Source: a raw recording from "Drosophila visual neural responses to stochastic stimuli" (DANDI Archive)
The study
The authors altered ion channel expression in single cell types of the fly's motion-detection circuit and used two-photon imaging during visual stimulation to ask how input timing relates to the speed tuning of direction-selective T4 (light-edge) and T5 (dark-edge) cells.

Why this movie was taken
It is one of many recordings across genotypes and flies, not chosen for its content. By its label (T4T5_GC6f_SloRNAi) this living female is a genetic control: slo RNAi transgene, no target cell type. T4/T5 neurons in the optic lobe carry GCaMP6f (brighter as calcium rises; 930 nm excitation). Left: fluorescence, fixed contrast. Right: dF/F against each pixel's 25th percentile in this clip, -100% black to +877.6% white, so zero is dark grey; dim pixels damped. Clip 0-59.69 s, 195 frames, four raw frames averaged (about 0.31 s each, assuming 13 Hz; the series header says 3 Hz). Only raw frames 1-780 of 12762 are included. Stimulus identity and times, scale and orientation are unknown. Frames appear already motion-corrected; 299 raw frames shifted over 8 px were moved back, leaving black areas and jumps, which can also affect the right panel. Stripes or uniform flicker are probably stray stimulus light. Bleaching is uncorrected.

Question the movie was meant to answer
Does T4/T5 calcium fluorescence change during the session in this control fly, and if so where and when?

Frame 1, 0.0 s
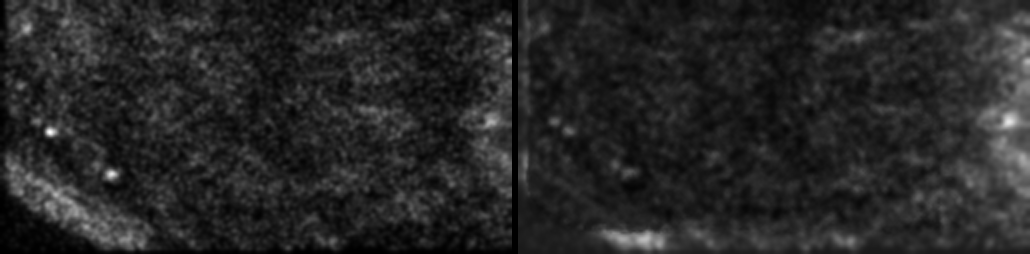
T4 and T5 neurons are the first direction-selective cells in the fly's motion pathway. In other work, T4 dendrites in the medulla collect light-edge signals and T5 dendrites in the lobula collect dark-edge signals. Each cell compares inputs from neighbouring points in space that arrive with different delays, so it depolarises most when an edge moves in its preferred direction. Calcium then enters, and the axons carry the signal to one of four direction-specific lobula plate layers. Slo, a calcium-activated potassium channel, helps repolarise neurons, so knocking it down in an input cell could alter the timing of that comparison. This control fly carries the RNAi transgene without a target cell type, so it should show ordinary T4/T5 responses.

At the start, most of the GCaMP6f-labelled tissue sits at low calcium: the neuropil is faint and grainy, and dF/F is near zero across the centre, with no layer standing out. An oblique band and two small puncta near it are brighter in raw fluorescence but mostly not in dF/F, so they probably reflect dense labelling, high resting signal or autofluorescence. Only the edge opposite the puncta and a patch beside the band exceed baseline. That could be activity, but tissue displacement at the borders is an equally good explanation until it repeats.

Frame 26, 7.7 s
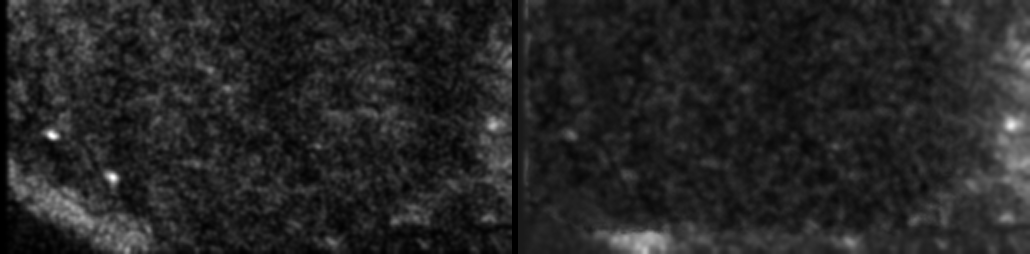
T4 and T5 neurons stay mostly near resting calcium over these eight seconds, after one brief exception. A short curved process beyond the upper punctum, absent at 0 s, is conspicuous at 0.6-0.9 s in raw fluorescence and several-fold above baseline in dF/F, and is lost in the grain by about 2.5 s. No margin is blanked and both puncta are sharp as it appears, so a calcium rise in one neurite is plausible. The puncta blur by 1.2 s, however, so focus also changed. The central neuropil remains faint, and no layer or row of columns rises and decays as GCaMP6f would after an edge crosses many receptive fields. Probably no effective motion reached most of these cells.

The sustained dF/F at the border opposite the puncta, and beside the oblique band, looks less like activity than my first note allowed. It holds nearly steady, vanishing at 1.8 and 2.5 s when large motion corrections blank those borders, then returning at once. Repeated blanking would lower the baseline there, so ordinary resting fluorescence would read as a rise. The puncta flicker without a lasting change, which fits small focus shifts better than signalling.

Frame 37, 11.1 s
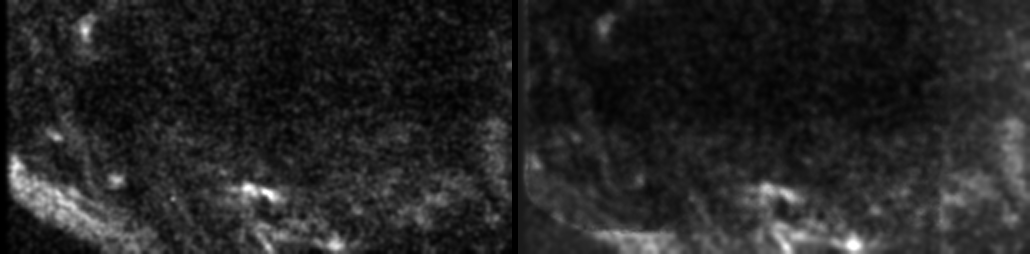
Small sets of labelled T4/T5 processes now raise their calcium one after another, the first candidate responses spread across the neuropil. By 9.2 s a thin, curved neurite near the puncta and finer strands beside the oblique band stand out in both raw fluorescence and dF/F. The long neurite fades by 9.8 s, as patches appear in the neuropil farther from the band, and one compact spot there persists to 11.1 s. At 10.8 s a bright swelling appears well away from it, at the field edge beyond the lower punctum, and at 11.1 s a branched group lights up beside it, slightly farther in. A moving edge reaching different cells' receptive fields in turn could produce this sequence. The stimulus is unknown, but the even background has been climbing since about 8 s, probably stray light from a brightening screen.

The puncta hold their positions, so sideways movement alone is a poor explanation. They have dimmed since 10 s, so some refocusing is possible. The dark half of the neuropil at 11.1 s is no fall in calcium: some of the raw frames averaged there were blanked.

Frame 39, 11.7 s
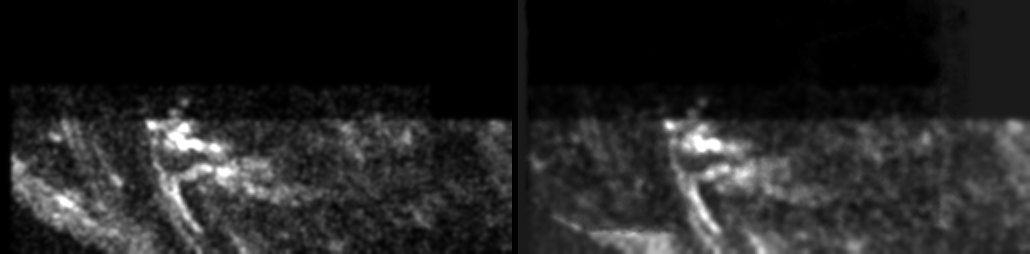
Calcium activity moves inward through T4/T5 processes, as expected if an edge reaches neighbouring retinotopic columns in turn. The group at the field edge at 11.1 s dims, and by 11.4 s a slender neurite and a beaded row of swellings are conspicuous farther from that edge in both raw fluorescence and dF/F. By 11.7 s the brightest swellings lie farther in again. The lower punctum keeps its place, so the advance can be measured from it and is not simple sideways drift. The neurite and beads suggest an axon and its terminal swellings, though cell type and layer remain unidentified.

A large correction occurs at the same time, blanking much of the field. It could come from brain movement, or from the earlier alignment step following the bright terminals, so processes entering the focal plane may still contribute. The two rows at 11.7 s could be one arbor doubled by averaging differently shifted raw frames, so the apparent branching is not secure. Decay in place once the image settles would favour calcium.

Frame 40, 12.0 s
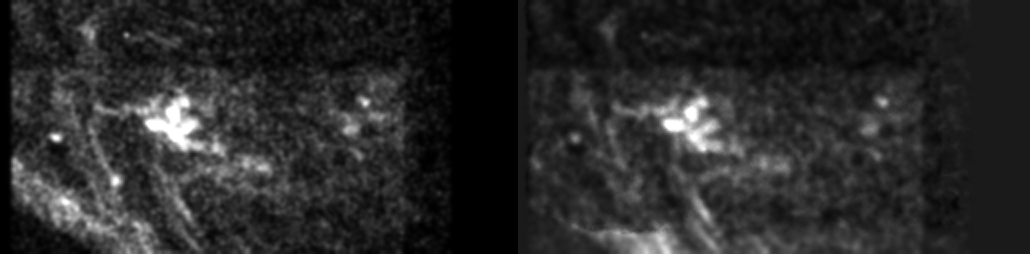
A compact cluster of swellings, probably T4/T5 axon terminals, now holds the strongest calcium signal, one step farther along the line followed since 10.8 s. It lies close to the upper of the two rows seen at 11.7 s and is bright in both raw fluorescence and dF/F. The lower row and slender neurite have faded, leaving faint strands. An edge that has moved on to the next receptive fields would do this, with calcium being cleared behind it; terminals could also retain calcium longer than the neurite because voltage-gated entry is concentrated there.

The lower punctum is sharp again and in place, and the cluster was inconspicuous when it was sharp before, which favours a real calcium rise over refocusing. The frame still has blank and dim margins, so differently shifted raw frames are mixed in it. With only one compact cluster left, the two-row arrangement looks more like averaging of shifted frames. Fainter spots also appear in the distant neuropil, too briefly to call a response.

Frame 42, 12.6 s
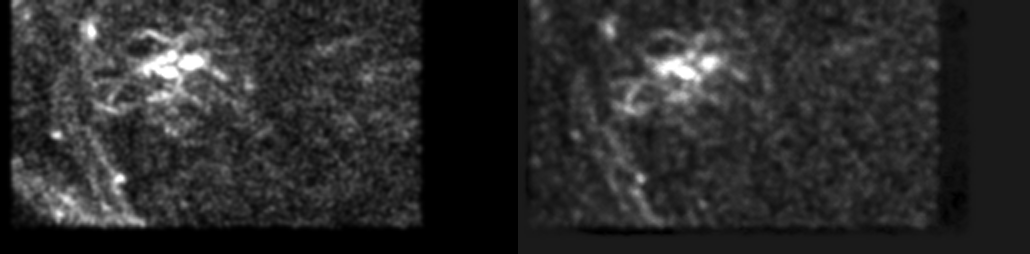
The strongest calcium signal keeps passing from one set of T4/T5 terminals to its neighbours, always away from the edge where it began. At 12.3 s the 12.0 s cluster has given way to separate bright swellings, with two new ones farther from the oblique band. By 12.6 s those outer swellings dominate in raw fluorescence and dF/F, while the group nearer the band has faded to thin strands and weak boutons. The advance has been nearly steady since 11.4 s, as expected of an edge crossing adjacent receptive fields at constant speed. The lobula plate, where T4/T5 axons end, is arranged retinotopically (PMC5582866).

Each site is bright for only one or two frames: the swellings that peak at 12.3 s lose half their dF/F rise within 0.3 s. The puncta stay in place and the lower one stays equally sharp, and the margins barely change from 12.3 to 12.6 s, so neither drift nor a focal tilt explains the progression well. Several neighbouring terminals are probably involved, rather than one or a few cells. The distant spots of 12.0 s have not persisted.

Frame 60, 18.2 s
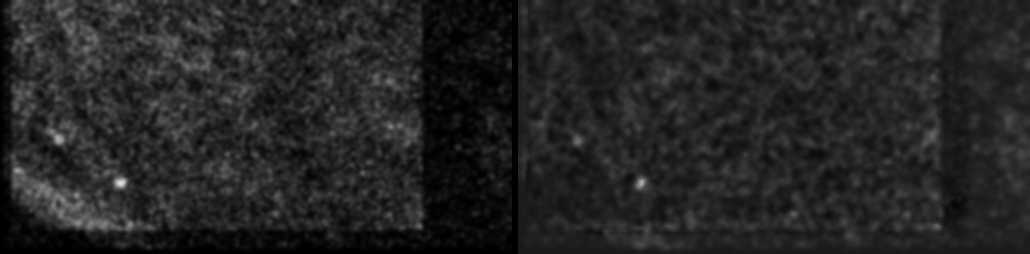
The sweep of T4/T5 activity reaches the field edge on the upper punctum's side, and the processes behind it return to resting calcium. At 12.9-13.5 s a beaded row, probably terminals, lights up to that edge, so activity has crossed the imaged neuropil in a little over two seconds. Only faint branches remain by 14.5 s. A weak streak lingers near the former cluster in raw fluorescence and dF/F until about 17.2 s, and no new group flares.

This is calcium decay in place, the test I proposed at 11.7 s. At the site of the 12.6 s swellings dF/F falls from about 790% to 370% in 0.6 s and to about 180% by 15.1 s, while the tissue stays aligned and the lower punctum remains sharp through 13.8 s. A return to another focal plane therefore explains little of the fade.

The even background stays about 40% above its earlier quiet level until about 20 s, probably stray light from a screen left bright. If so, the drive was a bright edge, which would make these mainly T4 responses, but that is inference.

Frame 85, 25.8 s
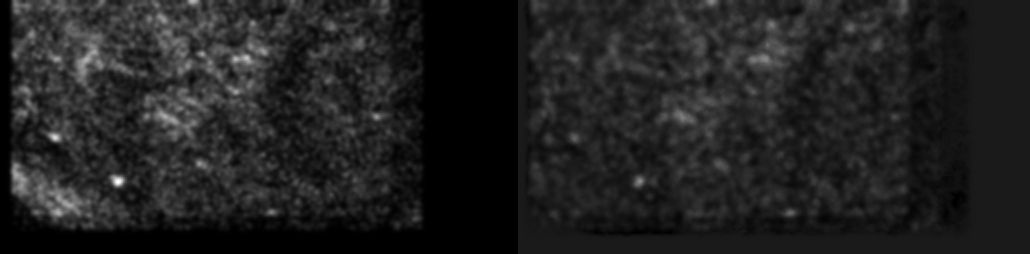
A second wave of activity crosses the T4/T5 terminals, in the same direction as the first. It is preceded at the field edge on the upper punctum's side by a compact cluster of swellings, probably terminals, that brightens from 21.2 s, peaks at 21.5-21.8 s and fades slowly; the first sweep ended at this site. At 23.4 s a branched arbor lights up near the edge beyond the lower punctum. The brightest swellings then lie progressively farther in at 23.7, 24.0 and 24.3 s, and approach the opposite edge by 24.9 s, leaving diffuse patches at 25.8 s. An edge moving at a similar speed across the same retinotopic columns would do this.

The margins change only moderately during the sweep and the lower punctum stays sharp and in place, so movement and refocusing are poor explanations. The even background has been falling since about 20 s. If this is stray light, the screen is darkening, and a dark edge driving T5 cells is the likelier cause.

A short neurite also appears at 20.6 s. The 19.4 s border flare lies in an often-blanked strip and probably reflects its low baseline.

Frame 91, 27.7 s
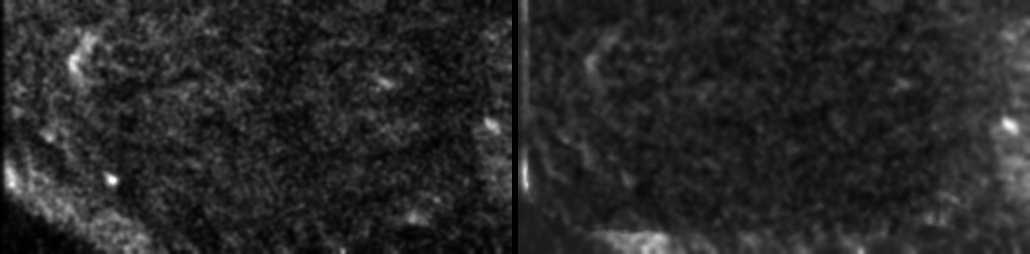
The second T4/T5 episode subsides, with most labelled neuropil returning toward resting calcium, as expected once drive weakens and calcium is cleared. The diffuse patches of 25.8 s resolve into fine strands at 26.2 s, then fade into the grain by about 27 s while the correction margins barely change. That favours calcium decay over sideways motion, although the sharper strands suggest focus also shifted.

One curved process beyond the puncta behaves differently: it is recognisable through most of the interval and is strongest at 27.7 s in raw fluorescence, but rises only modestly in dF/F. It may hold somewhat raised calcium, or simply be a well-labelled neurite coming into focus; the upper punctum's dimming suggests the plane changed.

The abrupt border brightening at 27.4 s is not good evidence of a new response. Tissue there reappears as the blank margin vanishes, and repeated blanking lowers its baseline. Its compact spot is bright in raw fluorescence too, so it is a real labelled structure, but when it brightened, if at all, was hidden.

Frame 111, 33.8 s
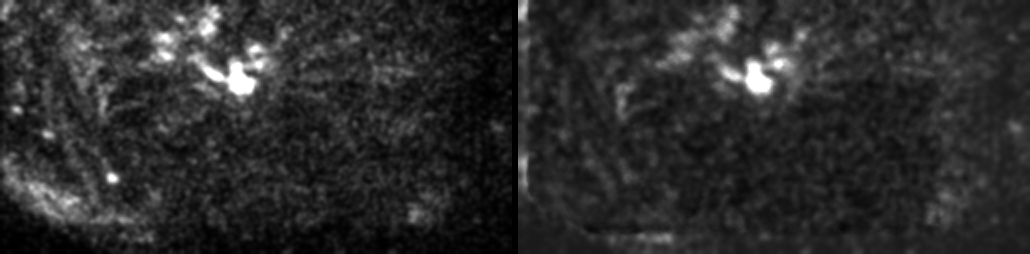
T4/T5 neurons stay near resting calcium for about five seconds, then a third episode begins, this time from the opposite side of the neuropil. At 32.9 s a long thin neurite near the puncta and a branched group beside it stand out in raw fluorescence and dF/F. By 33.2 s swellings light up near the field edge on the upper punctum's side, and by 33.8 s a cluster of swellings, probably axon terminals of several cells, is intensely bright slightly farther in. Voltage-gated calcium entry in terminals could produce such a steep rise, and an edge moving in the opposite direction to the first two would reach these columns first.

The 33.2-33.5 s brightening precedes the large correction, although the tissue is slightly displaced at 33.2 s, and the lower punctum is sharp at 33.8 s, so refocusing is a weak alternative. The roughly 11-12 s spacing of the three episodes suggests a repeating drive. The even background, low since about 28 s, is rising again, so a bright edge is likely if it is stray light.

The curved process vanishes at 28.6 s and returns briefly at 30.8 and 31.4 s, making the sustained calcium I suggested at 27.7 s unlikely.

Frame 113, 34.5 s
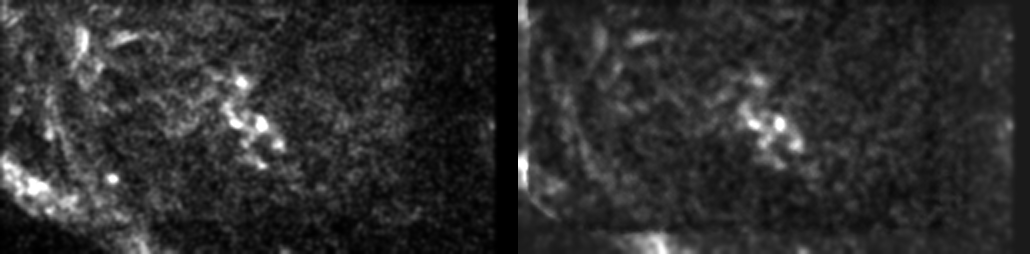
Calcium signal passes from one set of T4/T5 terminals to a neighbouring set within about 0.6 s, and it now travels toward the edge beyond the lower punctum, the reverse of the first two sweeps. The intense cluster of 33.8 s shrinks by 34.2 s while a diffuse patch appears on its lower-punctum side. By 34.5 s that patch has resolved into several separate swellings, and only a weak spot remains at the old site, in both raw fluorescence and dF/F. A moving edge driving neighbouring retinotopic columns in turn would do this, with calcium in the first terminals being cleared. Because each T4/T5 subtype prefers one direction and ends in its own lobula plate layer (PMC5582866), a reversed edge should recruit a different subtype, which cannot be resolved here.

The lower punctum stays equally sharp and in place, and dF/F at the old site falls by more than half within 0.6 s, so refocusing is not the simplest reading. The margins do shift sharply and thin neurites reappear near the puncta, so some change of plane may contribute, and the 34.2 s overlap may be two positions averaged together.

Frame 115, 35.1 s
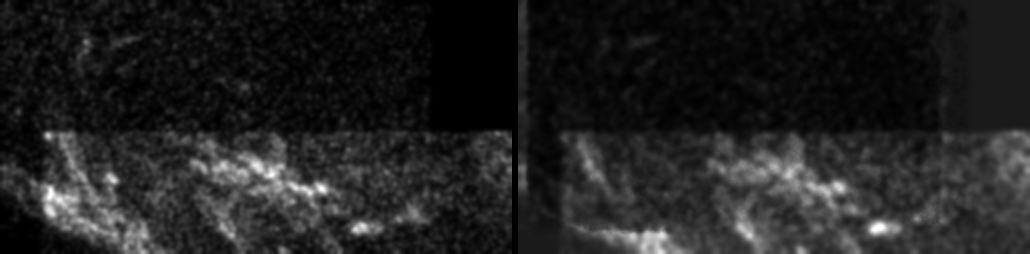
Calcium signal moves on to the next set of T4/T5 processes along the same line, closer to the edge beyond the lower punctum. By 34.8 s most of the swellings of 34.5 s have dimmed, and an elongated swelling linked to a beaded chain, probably axon terminals, dominates in both raw fluorescence and dF/F. A moving edge recruiting adjacent columns would do this.

The punctum and oblique band shift together at 34.8 s, so the tissue is incompletely realigned and part of the apparent advance is displacement; the punctum's dF/F rise there is an artefact. Measured from the punctum, however, the chain lies in nearly the same place at 35.1 s, which identifies it as one real arbor across both frames. It also remains beyond the swellings of 34.5 s, so the advance is not only displacement. Its dimming could be calcium clearance, but averaging shifted raw frames would also blur it.

At 35.1 s a separate swelling beyond the chain and a neurite nearer the band also appear, the swelling lying where a continuing sweep should arrive. Half the field is largely blanked, so refocused tissue is possible, and the darkness there is no fall in calcium.

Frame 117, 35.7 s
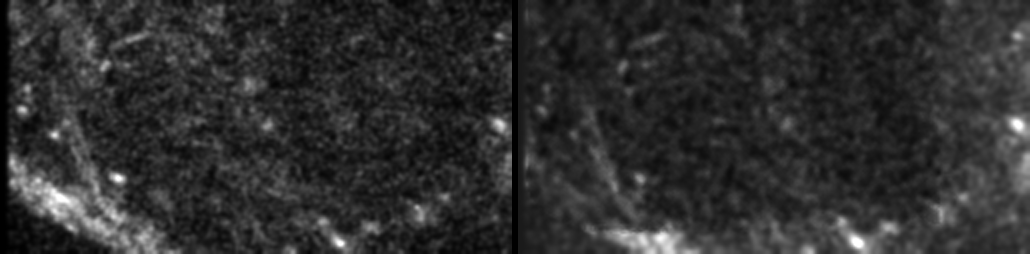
The third sweep reaches the field edge beyond the lower punctum, and T4/T5 calcium falls back across the neuropil behind it. The beaded chain of 35.1 s fades to a diffuse patch by 35.4 s and is gone at 35.7 s. The separate swelling beyond it instead brightens at 35.4 s, with a fainter one joined to it by a thin strand. By 35.7 s it has dimmed, and a nearby spot, barely visible before, is the brightest in both raw fluorescence and dF/F. Activity has taken about two seconds to cross the neuropil, much as in the first sweep, but in the reverse direction.

Measured from the lower punctum, the main swellings of this last row keep their places, so the handover is not sideways drift. Calcium rise and clearance in neighbouring terminals, as motion crosses adjacent receptive fields, explains it better than a small focal tilt.

The chain's loss is less certain, because the large correction ends at 35.7 s. The bright spots at the border opposite the puncta remain unreliable.

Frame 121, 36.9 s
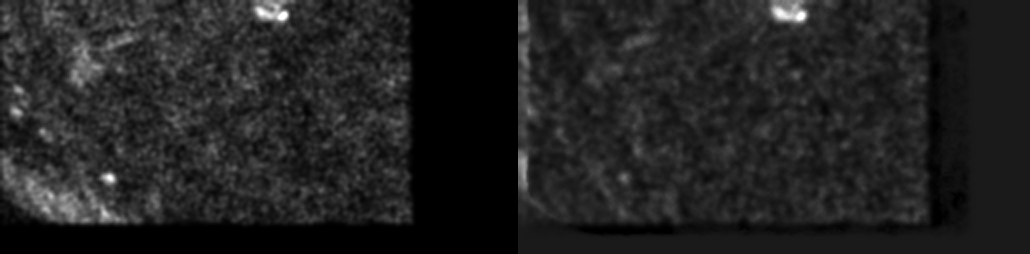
T4/T5 calcium falls away in the row of terminals active at 35.7 s, and then a different compact group, probably the terminals of one or a few cells, activates at the field edge across the neuropil. The row dims sharply by 36.0 s, when the tissue is slightly displaced. It stays dim at 36.3 s, when the lower punctum is back in place, so sideways shift does not explain the loss; clearance or a focus change could. One weak spot in the row persists to 36.6 s.

The new group is absent at 36.3 s, appears at 36.6 s and is intense by 36.9 s in raw fluorescence and dF/F. It keeps its position relative to the punctum and appears before the large correction, which favours a calcium rise, though brain movement beginning then could have changed focus. Its distance from the row argues against a simple handover between neighbouring columns. The border spot's disappearance at 36.9 s is only blanking.

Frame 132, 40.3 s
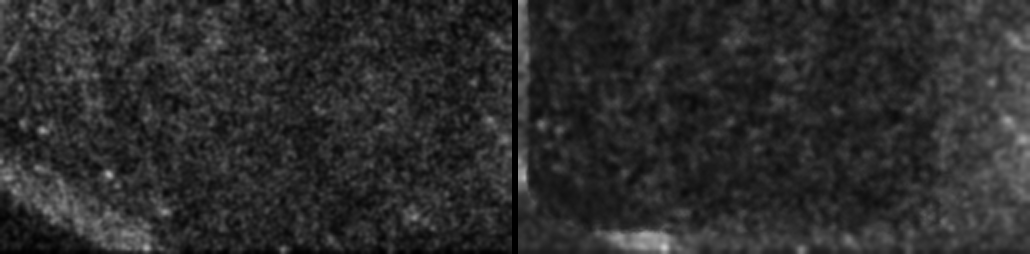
The third T4/T5 episode ends, and labelled processes return toward resting calcium, as expected once drive stops and calcium is cleared. The compact terminals at the field edge remain intense at 37.5 s, appearing as two adjoining swellings. They are clearly weaker in both raw fluorescence and dF/F by 37.8 s and gone by 38.8 s, with no neighbouring group taking over.

The swellings fade almost in place over about a second, a plausible pace for GCaMP6f decay, and the first part of the fall comes while the lower punctum is still fairly bright. The rest cannot be assigned to calcium. The upper punctum has been fading since 36.9 s and does not recover, and the lower one dims at 38.2 s and returns only partly at 39.4-39.7 s, so the focal plane has probably shifted for good. The diffuse patch deep to the oblique band fades too, but its dF/F was always slight, so it was probably resting fluorescence.

The broad border rise at 40.3 s is tissue reappearing over an artificially low baseline after blanking, not new activity. The even background is high again, as it was after the first sweep, which fits a screen left bright.

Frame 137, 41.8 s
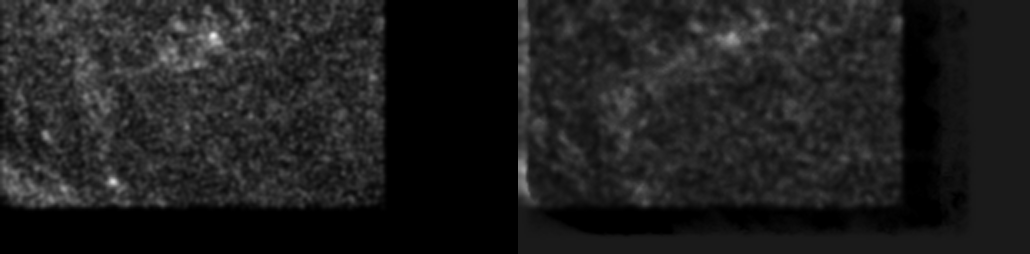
T4/T5 processes stay near resting calcium for about a second, then a weak fourth event may begin. A faint, thin neurite near the puncta appears by 41.5 s. At 41.8 s a compact bright swelling on an extended strand, probably an axon with a terminal, stands out near the field edge on the upper punctum's side, with a diffuse patch nearer the lower punctum, in both raw fluorescence and dF/F. It lies close to where terminals lit up at the end of the first sweep and again before the second, so these may be the same cells. Depolarisation opening calcium channels could explain the rise, but a large tissue correction coincides with it, so refocusing is equally plausible. The punctum is only slightly displaced, which rules out sideways drift alone.

The border swelling is a better candidate for activity than before: it is brighter at 41.2 s than at 40.3 or 41.5 s, all frames with that border unblanked. That could be a brief calcium transient, although the punctum is almost lost at 41.2 s, suggesting changed focus. Its loss at 41.8 s is only blanking.

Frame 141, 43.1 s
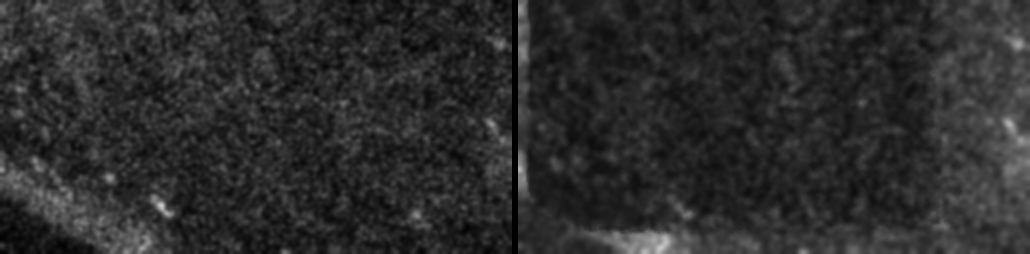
The fourth T4/T5 event proves brief and weak: several swellings, probably neighbouring axon terminals, brighten together and are almost lost within one frame. At 42.2 s the single swelling of 41.8 s has become a broader cluster with a trailing strand, as expected if depolarisation recruits more terminals. By 42.5 s only weak patches remain, and by 43.1 s the neuropil is near baseline. No group takes over farther along, so this is not a sweep like the earlier ones.

The focal plane is changing during this interval. The original lower punctum dims at 42.5 s and is almost absent at 42.8 s, while a third punctum, farther along the oblique band and barely visible before this episode, becomes the sharpest. A focal tilt therefore probably removed the terminals before their calcium cleared, and may also have brought them into view.

A curved process at the border opposite the puncta, faint at 42.8 s, is brighter by 43.1 s, but averaging with blanked frames probably diluted it earlier. The bright lower edge is reappearing band tissue over a low baseline.

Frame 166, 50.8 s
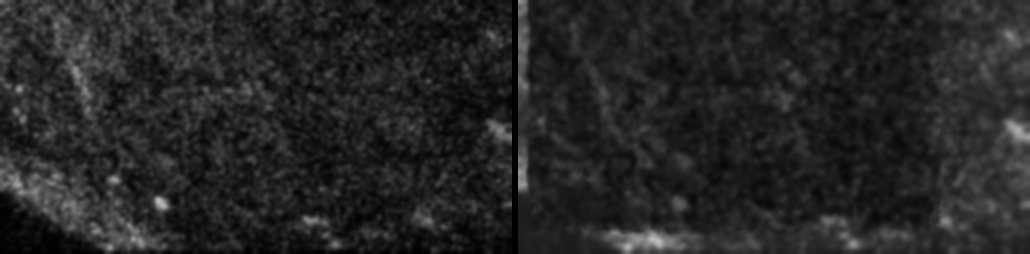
T4/T5 neurons rest for about a second, then a fifth episode sweeps part of the neuropil. At 45.5 s neuropil near the field edge on the upper punctum's side brightens, at 45.8 s swellings lie farther in, and at 46.2-46.5 s an intense cluster, probably terminals, is farther in still, with a weaker group alongside. By 46.8 s two fading branched patches mark the front, with slender neurites near the puncta, and by 48.3 s only a faint central patch remains. The progression runs the same way as the third sweep, as an edge crossing adjacent receptive fields would drive it.

No margin is blanked then, so no large correction accompanies the response. The third punctum varies between sharp and dim, however, and is displaced at 46.8 s, so some focal change accompanies it. The even background falls after about 46 s, so a dark edge acting on T5 is likely if that is stray light.

At 48.6-49.5 s a bundle of neurites near the puncta flares, several-fold in dF/F at its peak, and fades by 50 s. A brief calcium rise is plausible, though focus may contribute. The longer episodes begin about 11-13 s apart.

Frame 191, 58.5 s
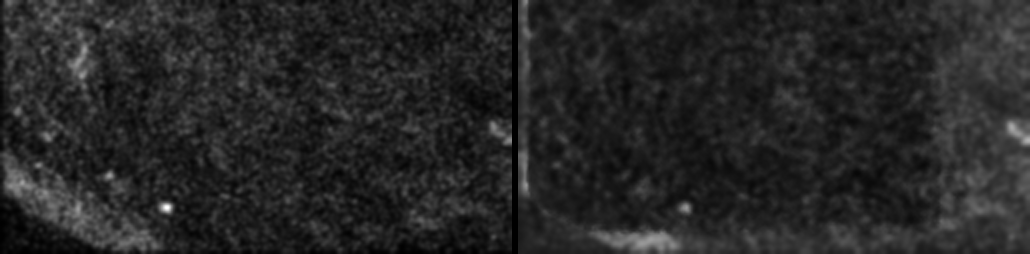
T4/T5 neurons stay near resting calcium through these eight seconds, as expected without effective motion drive. No group of swellings in the deeper neuropil brightens. One thin, branched neurite there rises modestly in raw fluorescence and dF/F at 52.3-52.6 s and is fading by 53 s, which could be a small response in a single cell or a neurite passing through focus. The even background stays low until about 56 s, which fits an unchanging dark screen, and then climbs slightly.

The other labelled structures that change do so singly. The third punctum is sharpest at 52.0, 53.2 and 58.5 s, while the original lower one dominates at 57.2 s, and small spots along the oblique band come and go. With no shared rise or steady decay, slight focal tilts explain this better than signalling, and show that focus can vary without producing an episode.

At 58.5 s a short neurite on the puncta side of the neuropil is clearer in raw fluorescence, but hardly in dF/F. The 11-13 s spacing would predict an onset near 57-58 s; this is too weak to count as one. The sustained border dF/F still probably reflects its low baseline.

